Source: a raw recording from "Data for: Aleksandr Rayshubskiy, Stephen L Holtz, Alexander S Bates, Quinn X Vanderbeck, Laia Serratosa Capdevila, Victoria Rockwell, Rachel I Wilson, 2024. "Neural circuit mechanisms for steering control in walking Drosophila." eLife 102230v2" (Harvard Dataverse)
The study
The authors ask how brain circuits control steering in walking Drosophila. This deposit holds 177 volumetric two-photon trials of the central complex from four experimental and four control flies. The collection was apparently made to image E-PG compass neurons while P-EN1 neurons are activated chemically; controls lack the P-EN1 driver. These aims and genotypes are inferred from file names.

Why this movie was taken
It is one trial of many (experimental fly 22, trial 5), not chosen for its content. The living fly is inferred to be tethered on a ball; walking is not shown. Top: green, inferred GCaMP6f in E-PG neurons (brighter when calcium rises); magenta, red detector, source unknown. Bottom: green dF/F of the same field, black-red-yellow-white for 0 to 2.0, baseline each pixel's 20th percentile. Inferred puffs (presumably ATP, to open P2X2 channels in P-EN1) at 16.4, 25.4, 38.8, 50.5 and 58.6 s; dose and site unrecorded. 250 frames, 0.2421 s each, 0 to 60.5 s. Each is the mean of 3 volumes of 16 planes (nominal step 5 µm), so depths overlap. Smoothed; no motion correction, so brain movement can alter dF/F. Neuropil, orientation and scale not given.

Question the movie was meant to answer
Does the strength or location of the green calcium signal change during the trial, and is any change related in time to the puffs?

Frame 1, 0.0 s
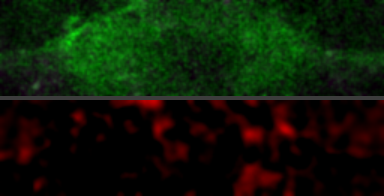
E-PG neurons, the fly's compass cells, carry a heading estimate. From other work, each E-PG samples one wedge of the ellipsoid body and projects to the protocerebral bridge; recurrent excitation and broad inhibition normally confine activity to one bump. P-EN1 neurons receive E-PG input in the bridge and return excitation to the ellipsoid body shifted by about one wedge, so unequal left and right P-EN1 activity during turning pushes the bump around the ring. The puffs probably test this link: ATP would open P2X2 channels, depolarise P-EN1 cells and drag or recruit E-PG activity.

Here, before any puff, GCaMP6f fills a broad neuropil with two brighter flanks and a dimmer middle, which may be the ellipsoid body, though its identity is not recorded. The flank with the strongest raw fluorescence sits almost entirely at its own baseline in dF/F, so that brightness probably reflects dense neurites or indicator rather than raised calcium. Modest elevations, well below the top of the scale, are scattered from the middle to the opposite flank, and some lie outside the bright neuropil. They form no single convincing bump. The E-PG population therefore looks weakly active, or its bump is hidden by noise, overlapping depths and possible brain movement.

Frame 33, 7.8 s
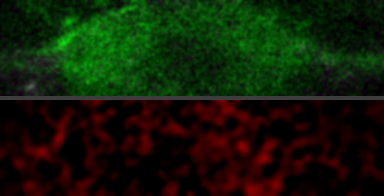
E-PG neurons in the dimmer flank hold a weak, fairly steady calcium elevation without any puff. After a brief rise at 0.5 s and a dip to about 0.1 dF/F at 1.2 to 1.5 s, the flank stays mostly between 0.2 and 0.35 through 7.8 s once brain movement is allowed for, while the bright flank and most of the middle stay near 0.1 or below. The elevation neither travels nor builds, which makes it a better candidate for a weak bump than anything at 0 s. Recurrent excitation could hold such a bump, and low arousal or a standing fly could keep it weak; walking is not shown, so that is a guess.

The more coherent patches at 5.1 and 6.6 s are not evidence of stronger firing. At both moments the brain shifts for a frame or two, raising dF/F beside the bright flank and along the opposite lateral process, and the flank shows no distinct rise once the shift is allowed for. Any puff response must therefore exceed this weak level and not coincide with a shift.

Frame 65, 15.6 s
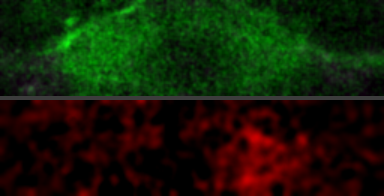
E-PG neurons in the dimmer flank raise their calcium in several weak episodes, still before any puff, so the compass network produces these without added P-EN1 drive. The flank climbs to about 0.4 dF/F at 8.7 to 9.0 s, dips near 9.7 s, then reaches about 0.5 at 10.7 to 11.4 s, the clearest episode so far because the brain is almost still. It falls to about 0.1 by 12.2 s and recovers to between 0.2 and 0.4 from 13.1 to 15.6 s, while the brighter flank stays mostly near baseline.

Repeated activity in one sector while the rest stays low fits a bump of varying strength at a roughly stable heading, with broad inhibition probably quieting the other wedges. Episodes lasting up to a second probably reflect waxing and waning firing as well as GCaMP6f decay. The brain makes its largest shifts at 8.0 and 9.2 to 9.5 s, so the edge-shaped dF/F at those moments is not neural; the rise at 9.0 s and the episode after 10.7 s fall between and after them.

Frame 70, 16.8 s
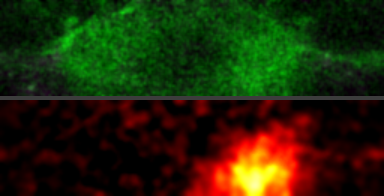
E-PG neurons in the dimmer flank raise their calcium abruptly at the first puff, to about three times the largest earlier episode. Just beforehand, at 16.0 to 16.3 s, they show only their usual weak elevation of about 0.3 dF/F. At 16.5 s, in the first frame after the puff time, dF/F doubles to about 0.6; by 16.8 s it nears the top of the scale close to the lower limit of the imaged field, where the response may be cut off.

Raw GCaMP6f brightens there too while the opposite flank's sharp border holds its position, so movement is an unlikely cause. The likely chain is ATP opening P2X2 channels, P-EN1 firing, and excitation of the E-PG neurons they contact, amplified by recurrent loops; in other work, optogenetic activation of P-EN neurons reliably raises E-PG calcium (PMC5440168). The opposite flank stays near baseline, which suggests focal drive, perhaps sharpened by inhibition. A pressure artefact or direct ATP action on E-PG cells remains possible; repeat puffs and controls must test this.

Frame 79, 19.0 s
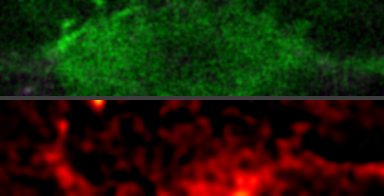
E-PG neurons in the stimulated flank reach their calcium peak at 17.0 s, about 0.6 s after the puff, when dF/F hits the top of the scale and raw GCaMP6f brightens with it. By 17.5 s about two thirds of that rise is gone, so strong firing probably ended soon after the peak: GCaMP6f decays over a few hundred milliseconds, and ATP is probably diluted and broken down quickly.

An elevation of about 0.7 dF/F then persists in the same sector through 18.7 s, more than twice the usual level before the puff. Recurrent excitation may be holding a bump there, though lingering ATP could do the same.

At 19.0 s E-PG activity begins to spread into the lower middle while the stimulated flank declines. The brain also shifts downward at this moment, so dF/F outlines the bright border and the lateral process on the other side, but the middle's rise, from about 0.1 at 18.5 s to nearly 0.5, remains once the shift is allowed for. The opposite flank stays low, so the bump may be starting to move rather than lighting the whole ring.

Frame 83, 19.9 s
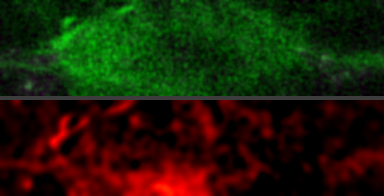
E-PG activity continues to change place: the patch slides along the lower limit of the imaged field, from the stimulated flank into the middle, toward the flank that has stayed quiet. At 19.2 s dF/F spans the old and new sites; by 19.4 s it is concentrated and stronger at the new one, while the old site falls below its level before the puff. It varies at the new site but stays there through 19.9 s.

Gain beside loss is what a moving bump should show: newly driven wedges fire while inhibition and loss of excitation silence the old ones. Edge outlines are faint at 19.2 to 19.4 s, and raw GCaMP6f brightens slightly at the new site, so movement is an unlikely full explanation; a small shift adds an outline along the bright flank's border by 19.9 s. The lateral process beside that flank also brightens. E-PG cells send axons out of the ellipsoid body to the gall (PMC5440168), so this may be their output carrying the same signal.

P-EN1 input probably shifts the bump, but about 3 s after the puff, a spontaneous turn is as plausible as a delayed ATP effect.

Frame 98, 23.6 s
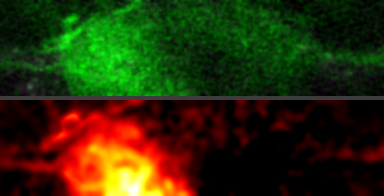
E-PG activity reverses direction, then moves strongly into the previously quiet flank. The patch first weakens and spreads back toward the stimulated side at 20.4 to 21.1 s. It regroups in the middle by 21.9 s, intensifies as it shifts toward the bright flank at 22.4 to 22.8 s, and fills much of that flank at 23.6 s, reaching the top of the dF/F scale. Raw GCaMP6f brightens throughout the flank, far more than its faint edge outlines can explain, so movement is not the main cause.

Meanwhile the stimulated flank falls below even its weak level before the first puff, as expected if shifted excitation recruits neighbouring wedges and broad inhibition silences distant ones. Turning could drive the shift through P-EN1 cells, and faster walking or arousal could raise the gain, but behaviour is unseen.

The last listed puff came about 6 s before this shift began at 22.4 s, so direct ATP drive is unlikely. The compass can therefore reach puff-like calcium unprompted, and only timing and location can identify a puff response.

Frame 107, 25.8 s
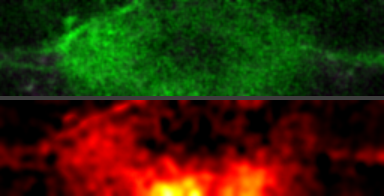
The second puff coincides with a rapid relocation of E-PG activity. Beforehand, E-PG neurons in the bright flank sustain a single compact bump: it settles away from the lower limit of the field, saturates dF/F by 24.3 s, dips at 24.8 s and saturates again by 25.3 s, while the stimulated flank stays near baseline. Recurrent excitation with broad inhibition could hold this place, while changing gain alters its strength.

By 25.8 s, about 0.4 s after the puff, that flank falls to a modest elevation, and strong dF/F appears along the lower middle and into the stimulated flank. Raw GCaMP6f shows the same exchange with the borders nearly still, so movement cannot explain it. P-EN1 input probably recruits these wedges, and inhibition then suppresses the old bump; the leftover signal may partly be indicator decay.

This second timed response, partly overlapping the first site, strengthens the case for a puff effect. Still, the bump also moved without a puff, and these frames cannot distinguish a jump from a fast slide.

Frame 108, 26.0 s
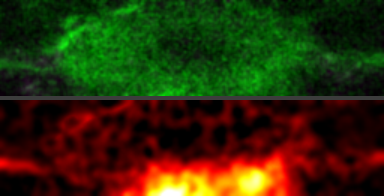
E-PG neurons complete most of the exchange begun at the second puff: the old bump in the bright flank has lost most of its calcium, while the newly recruited sector fires harder. Within one 0.24 s step, that flank's dF/F halves again, to about 0.3 from a peak near 1.8 before the puff. This supports the idea that the signal at 25.8 s was partly indicator decay after firing had dropped, probably under broad inhibition from the new activity, though a weak remainder is left.

About 0.6 s after the puff, dF/F saturates at the lower middle and nears saturation at a second peak toward the stimulated flank, with raw GCaMP6f brighter there too. P-EN1 drive may be exciting several wedges at once, more than a single compact bump would hold. The two peaks could also be parts of one broad bump cut off by the field's lower limit.

The lateral process beside the bright flank brightens while the brain is in place, so movement does not explain it. E-PG axons leaving the ellipsoid body for the gall (PMC5440168) probably carry the recruited cells' calcium outward.

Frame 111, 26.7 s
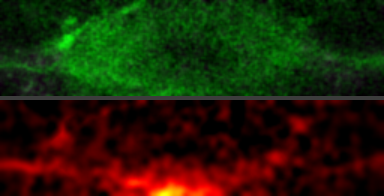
E-PG activity narrows from two sites toward one, as the puff-recruited neurons toward the stimulated flank lose their calcium faster than those at the lower middle. Both peaks weaken at 26.2 s. By 26.5 s the flank has fallen to about 40% of its peak while the middle keeps nearly 80%; by 26.7 s the flank is at about 0.4 dF/F, above its empty state just before the puff, and the middle has also dropped to half its peak. A weak shoulder extends toward the bright flank.

The flank's fall to less than half by about 1.1 s after the puff matches the timing after the first puff, so a brief ATP-driven P-EN1 volley is probably ending there. The middle wedges may last longer through recurrent excitation while broad inhibition hastens the flank's loss. This unequal decay favours two separately driven groups over the single broad bump I suggested at 26.0 s.

The brain stays within its usual jitter, so movement does not explain the flank's loss, and the lateral process beside the bright flank stays bright, consistent with continued E-PG output from the middle.

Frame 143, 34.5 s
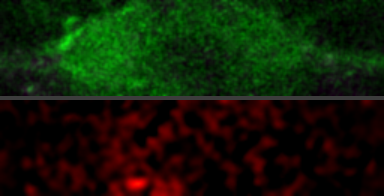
E-PG activity shifts from the lower middle toward the bright flank without a new puff, then fades. The puff-recruited flank keeps a weak elevation of about 0.3 dF/F until 28.4 s and empties by 28.7 s, just as E-PG neurons between the middle and the bright flank strengthen. Their calcium peaks near 29.3 s, with weaker dF/F extending into that flank and raw GCaMP6f brighter there. The patch fades in place from 30.4 s, to less than half by 31.8 s, and is weakest near 32.8 s. At that moment the stimulated flank rises briefly to 0.4 with the brain still nearly in place, so activity may flicker across to it. Only weak signal, with one small focus, remains by 34.5 s.

This late activity outlasts the main response to the puff, so recurrent excitation probably sustains it, while P-EN1 input during a turn, or recovery from the puff's displacement, could shift it. The slow fade suggests waning network drive. In other work the bump often weakens when flies stand still, but walking is unseen here.

The brain moves downward at 27.7 to 28.2 and 33.0 to 33.3 s, producing edge-shaped dF/F, but the shift of activity is clear once the borders are back in place at 28.4 to 28.9 s.

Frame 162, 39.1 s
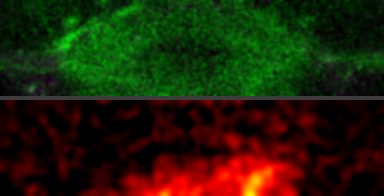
E-PG neurons in the stimulated flank respond to a puff for the third time, so timing and place now both support a P-EN1-driven effect. That flank is near baseline at 38.4 s. By 39.1 s, about 0.3 s after the puff, its dF/F is high at the lower limit of the field and raw GCaMP6f is brighter there, with the borders nearly still.

Before the puff, a weak bump had re-formed without stimulation. A diffuse rise across both flanks at 35.2 s, perhaps arousal or a depth shift, gave way to a patch low in the bright flank at 36.0 to 36.9 s. This strengthened near the lower middle by 37.7 s, then weakened and crept further toward the middle by 38.4 s.

Within one frame of the flank's rise, the bump loses its side toward the bright flank while the middle wedges rise, so activity as a whole moves toward the stimulated flank instead of simply being added to. Inhibition may already be silencing the most distant wedges, with ATP-driven P-EN1 input exciting both the flank and the middle. The two peaks resemble those after the second puff.

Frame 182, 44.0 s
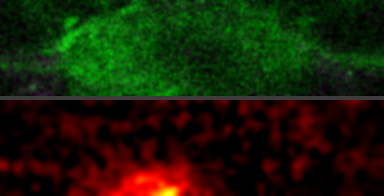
E-PG neurons in the stimulated flank and the middle peak together after this puff and then fade together, before activity reappears in two places in turn. The flank peaks at 39.4 s, about 0.6 s after the puff, at nearly twice the middle's dF/F, with a rise along its outer side. By 39.9 s both have lost nearly half their calcium, and by 40.1 to 40.3 s the flank is down to a quarter of its peak and no higher than the middle, so neither sector clearly wins. This differs from the second puff, when the middle outlasted the flank, but the flank's own decay is about as fast, as expected if each ATP-driven P-EN1 volley is brief.

Only weak activity remains at 41.3 to 42.3 s, mostly low in the middle. Without a listed puff, the flank rises to about 0.7 at 43.0 s; the brain shifts briefly at 42.8 s but is back in place while the flank is still high. By 44.0 s it is near baseline while E-PG neurons between the middle and bright flank fire strongly, with raw GCaMP6f brighter and borders nearly still. A turn acting through P-EN1 is plausible, though walking is unseen. Such rapid unprompted relocation means speed alone cannot identify a puff effect.

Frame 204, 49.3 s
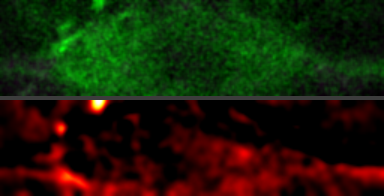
E-PG neurons hold the unprompted bump for about 1.5 s, then lose it quickly, and a weak trace of activity passes back toward the stimulated flank. dF/F between the middle and the bright flank stays strong through 45.4 s and falls by more than half by 45.9 s. At 45.9 to 46.2 s the stimulated flank rises to about 0.4 dF/F, with activity spanning from it to the lower middle and the brain in place; by 47.4 s both are low. A sudden fall beside a weak gain elsewhere fits a bump that slips sideways as its drive fails, rather than one simply dying in place. A small turn followed by a pause in walking could do this, but behaviour is unseen.

At 49.3 s the brain moves downward, carrying the flank border and lateral processes with it and bringing a bright structure in from above, so the saturated dF/F there is not an E-PG response. Part of the diffuse rise in the stimulated flank remains when the shift is allowed for, so some real activity is likely. It precedes the next puff by over a second, and makes a poor baseline for judging it.

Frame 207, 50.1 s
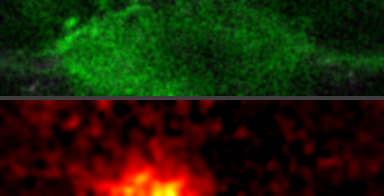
E-PG activity moves, without a puff, from the stimulated flank to wedges between the middle and the bright flank, and grows strongly there. At 49.6 s the stimulated flank's dF/F sharpens into a moderate patch, about 0.6 once the brain's remaining displacement is allowed for. At 49.8 s, with the brain nearly back in place, weak activity spans both sites along the lower limit of the field. By 50.1 s the new site nears the top of the scale, raw GCaMP6f brightens there, and the stimulated flank is near baseline.

This repeats the flank-then-middle sequence of 43.0 to 44.0 s. Recurrent excitation probably builds the new bump while broad inhibition silences the old one; a turn acting through P-EN1 could drive the shift, but walking is unseen.

The next listed puff is still about 0.4 s away, so it meets a strong bump outside its usual target flank. A fall here and a rise in that flank would be telling, though spontaneous moves are just as fast.

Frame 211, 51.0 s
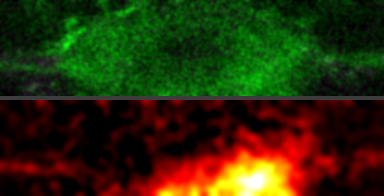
E-PG neurons in the stimulated flank respond to a puff for the fourth time, and this is the cleanest test so far: the flank was near baseline from 50.1 to 50.5 s, while a strong bump held its place between the middle and the bright flank. At 50.8 s a weak second focus appears in the flank while the old bump still peaks at the lower middle. By 51.0 s, about 0.5 s after the puff, the flank saturates dF/F and raw GCaMP6f brightens strongly there, with the brain almost still.

The new focus growing apart from the old peak favours a jump, with P-EN1 cells probably exciting distant wedges directly, over the fast slide left open at 25.8 s. The old bump has lost its side toward the bright flank but remains strong at the lower middle, so inhibition may still be incomplete, or P-EN1 input may be driving those wedges too. The lateral process beside the bright flank is bright along with the middle, probably E-PG axons carrying that activity out of the neuropil. Spontaneous moves remain possible individually, but four timed rises in one flank make coincidence less likely.

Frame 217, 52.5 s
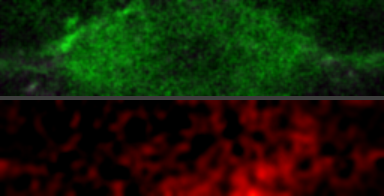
E-PG neurons in the stimulated flank outlast the middle this time and then fade without handing activity to another sector. Their calcium holds near the top of the dF/F scale through 51.3 s, about 0.8 s after the puff, with a weaker rise along the flank's outer side. Both sites begin to fall at 51.5 s, but the old bump at the lower middle falls further: by 51.8 s it is down to roughly a third of its strength while the flank keeps more than half. That order fits inhibition from the flank hastening the loss of a leftover bump, making continued P-EN1 drive to the middle wedges less likely.

The flank then fades in place, to a low elevation by 52.5 s, with raw GCaMP6f dimming and the borders nearly still. A fade of over a second probably combines indicator decay with waning firing as ATP clears. The outcome differs from the second puff, when the middle lasted longer, and from the third, when the two faded together. Because the old bump does not return here, the puff seems to displace it rather than mask it briefly.

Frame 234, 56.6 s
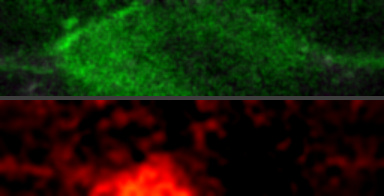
E-PG neurons rebuild a strong bump between the middle and the bright flank, about 5 s after the last listed puff. First the stimulated flank keeps a modest elevation of about 0.5 dF/F through 53.5 s, then drops to noise by 53.9 s, so residual activity there lasts about 3 s after the puff. Weak activity then shifts between the lower middle and the flank, which rises briefly again near 54.7 s. From 55.6 s the lower-middle wedges ignite, nearing the top of the scale by 55.9 s, and by 56.6 s the bump is broader, less intense and further toward the bright flank. Raw GCaMP6f brightens with it. The lateral process beside that flank brightens too with little brain movement, as E-PG axons carrying the bump's activity would.

As the bump ignites, the stimulated flank becomes emptier than during the quiet spell, as expected from broad inhibition scaling with total E-PG activity. Renewed walking or a turn through P-EN1 could trigger this, but behaviour is unseen.

The displaced bump was thus absent for several seconds, yet activity does return near its old place, perhaps by re-anchoring to heading cues or by chance.

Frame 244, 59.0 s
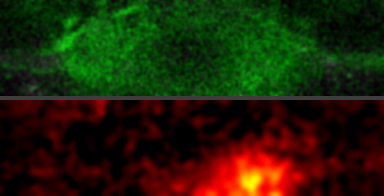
E-PG neurons in the stimulated flank respond to a puff for the fifth time out of five, jumping from near baseline at 58.6 s to high dF/F by 59.0 s, about 0.4 s after the puff. Raw GCaMP6f brightens across the flank, and the brain is almost still, so movement cannot explain so broad a rise.

Beforehand, the unprompted bump between the bright flank and the lower middle was already waning from about 57.6 s, to a modest, broad patch by 58.6 s. Its side toward the bright flank is almost gone by 58.8 s, while the stimulated flank has barely begun to rise, so inhibition from the new activity cannot have started this decline. The lower middle changes little as the flank jumps, staying near 0.4 dF/F, so the old bump is neither clearly suppressed nor strengthened there. That fits focal drive to the flank arriving when the network held only a weak competitor.

A repeatable target despite varying prior activity suggests that ATP reaches a fixed P-EN1 group. Without controls, direct ATP or pressure effects on E-PG cells remain possible.

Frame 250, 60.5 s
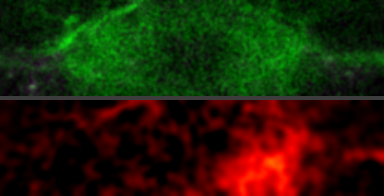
E-PG neurons in the stimulated flank take over fully, then stay active as the recording ends. Their calcium saturates dF/F by 59.3 s, about 0.7 s after the puff, and remains there at 59.5 s, with raw GCaMP6f bright across the flank. It drops sharply by 59.8 s, probably as ATP clears and P-EN1 firing ends. A moderate tail follows, spreading briefly toward the middle at 59.8 to 60.0 s before regrouping in the flank by 60.3 s.

At 60.5 s, about 1.9 s after the puff, the flank is still clearly raised while the bright flank has no bump, so recurrent excitation or lingering ATP may be sustaining it. Edge-shaped dF/F on the opposite border suggests slight brain movement, so the patch's apparent spread away from the field's lower limit is uncertain.

Across the trial, all five puffs were followed within a second by a rise in this flank, although similarly strong bumps arose elsewhere unprompted. Timing and place, rather than size, support a puff effect; only controls can assign it to P-EN1.

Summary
E-PG compass neurons carry a heading estimate. From other work, recurrent excitation and broad inhibition confine their activity to one bump, which P-EN neurons push round the ellipsoid body during turns (PMC5440168). Here, E-PG neurons in the dimmer flank showed only a weak elevation, about 0.3 dF/F, before the first puff. At 16.8 to 17.0 s that flank rose to about 2.0, then faded. From 19.0 s activity moved without a puff into the middle and reached the bright flank by 23.6 s. The second puff (25.4 s) replaced that bump with activity at the lower middle and the dimmer flank; the middle outlasted the flank. After the third, fourth and fifth puffs (38.8, 50.5, 58.6 s), the dimmer flank rose within about 0.5 s; it faded together with the middle after the third, but lasted longer than the middle after the fourth and fifth. Between puffs, bumps re-formed between the middle and bright flank (29.3, 44.0, 50.1, 55.9 s), and the dimmer flank rose briefly unprompted (32.8, 43.0, 46.0, 49.6 s). Competition between wedges, probably through inhibition, would explain these exchanges. The lateral process beside the bright flank brightened with activity in the lower middle even when the brain was still, so it probably holds E-PG axons.

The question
Yes, for this trial. Calcium changes in both strength and place, and all five puffs were followed within a second by a rise in the same flank: 16.8 to 17.0, 25.8 to 26.0, 39.1, 50.8 to 51.0 and 59.0 to 59.3 s. The mean rise at the best site, about 0.8 dF/F, exceeds what randomly chosen times give (95% below about 0.3). The brain's large shifts, such as 9.2, 33.0 and 49.3 s, do not coincide with these responses, so movement is not the cause. Similarly strong, fast changes did occur without puffs (23.6, 50.1 s), so timing and place carry the case.

Other trials point the same way. In another trial of this fly (trial 15) and one each of experimental flies 19 and 17, puffs were followed by a rise at a consistent place in each (mean 0.5 to 1.1 dF/F, above chance). In a control trial without the P-EN1 driver (fly 01), seven puffs gave no consistent rise anywhere (at most 0.07), although its own bumps moved freely. This favours P-EN1 drive over direct ATP or pressure effects, but it is one control trial, and dose and puff site are unrecorded. Walking records are needed to rule out puff-evoked turning.

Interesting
1. The puff's target is consistent but its outcome varies: the middle outlasted the flank after the second puff, the two faded together after the third, and the flank lasted longer after the fourth and fifth. Pre-existing bump position or strength may bias the competition. Moderately sure of the difference, unsure of the cause; test by triggering puffs at set bump positions and strengths.

2. At 50.8 s a second focus grew in the flank while the old bump persisted, suggesting a jump rather than a slide. Fairly sure two sites coexisted, less sure that nothing moved between them, given the cropped field. Test with faster imaging of the whole ring and focal P-EN1 activation.

3. Unprompted activity lay mostly in the dimmer flank before the first puff, but later bumps repeatedly re-formed between the middle and bright flank. This could reflect a lasting shift in the compass's offset from visual cues, or simply a new heading. Low confidence from one trial; test by comparing bump position with cue position before and after puffs, including controls.

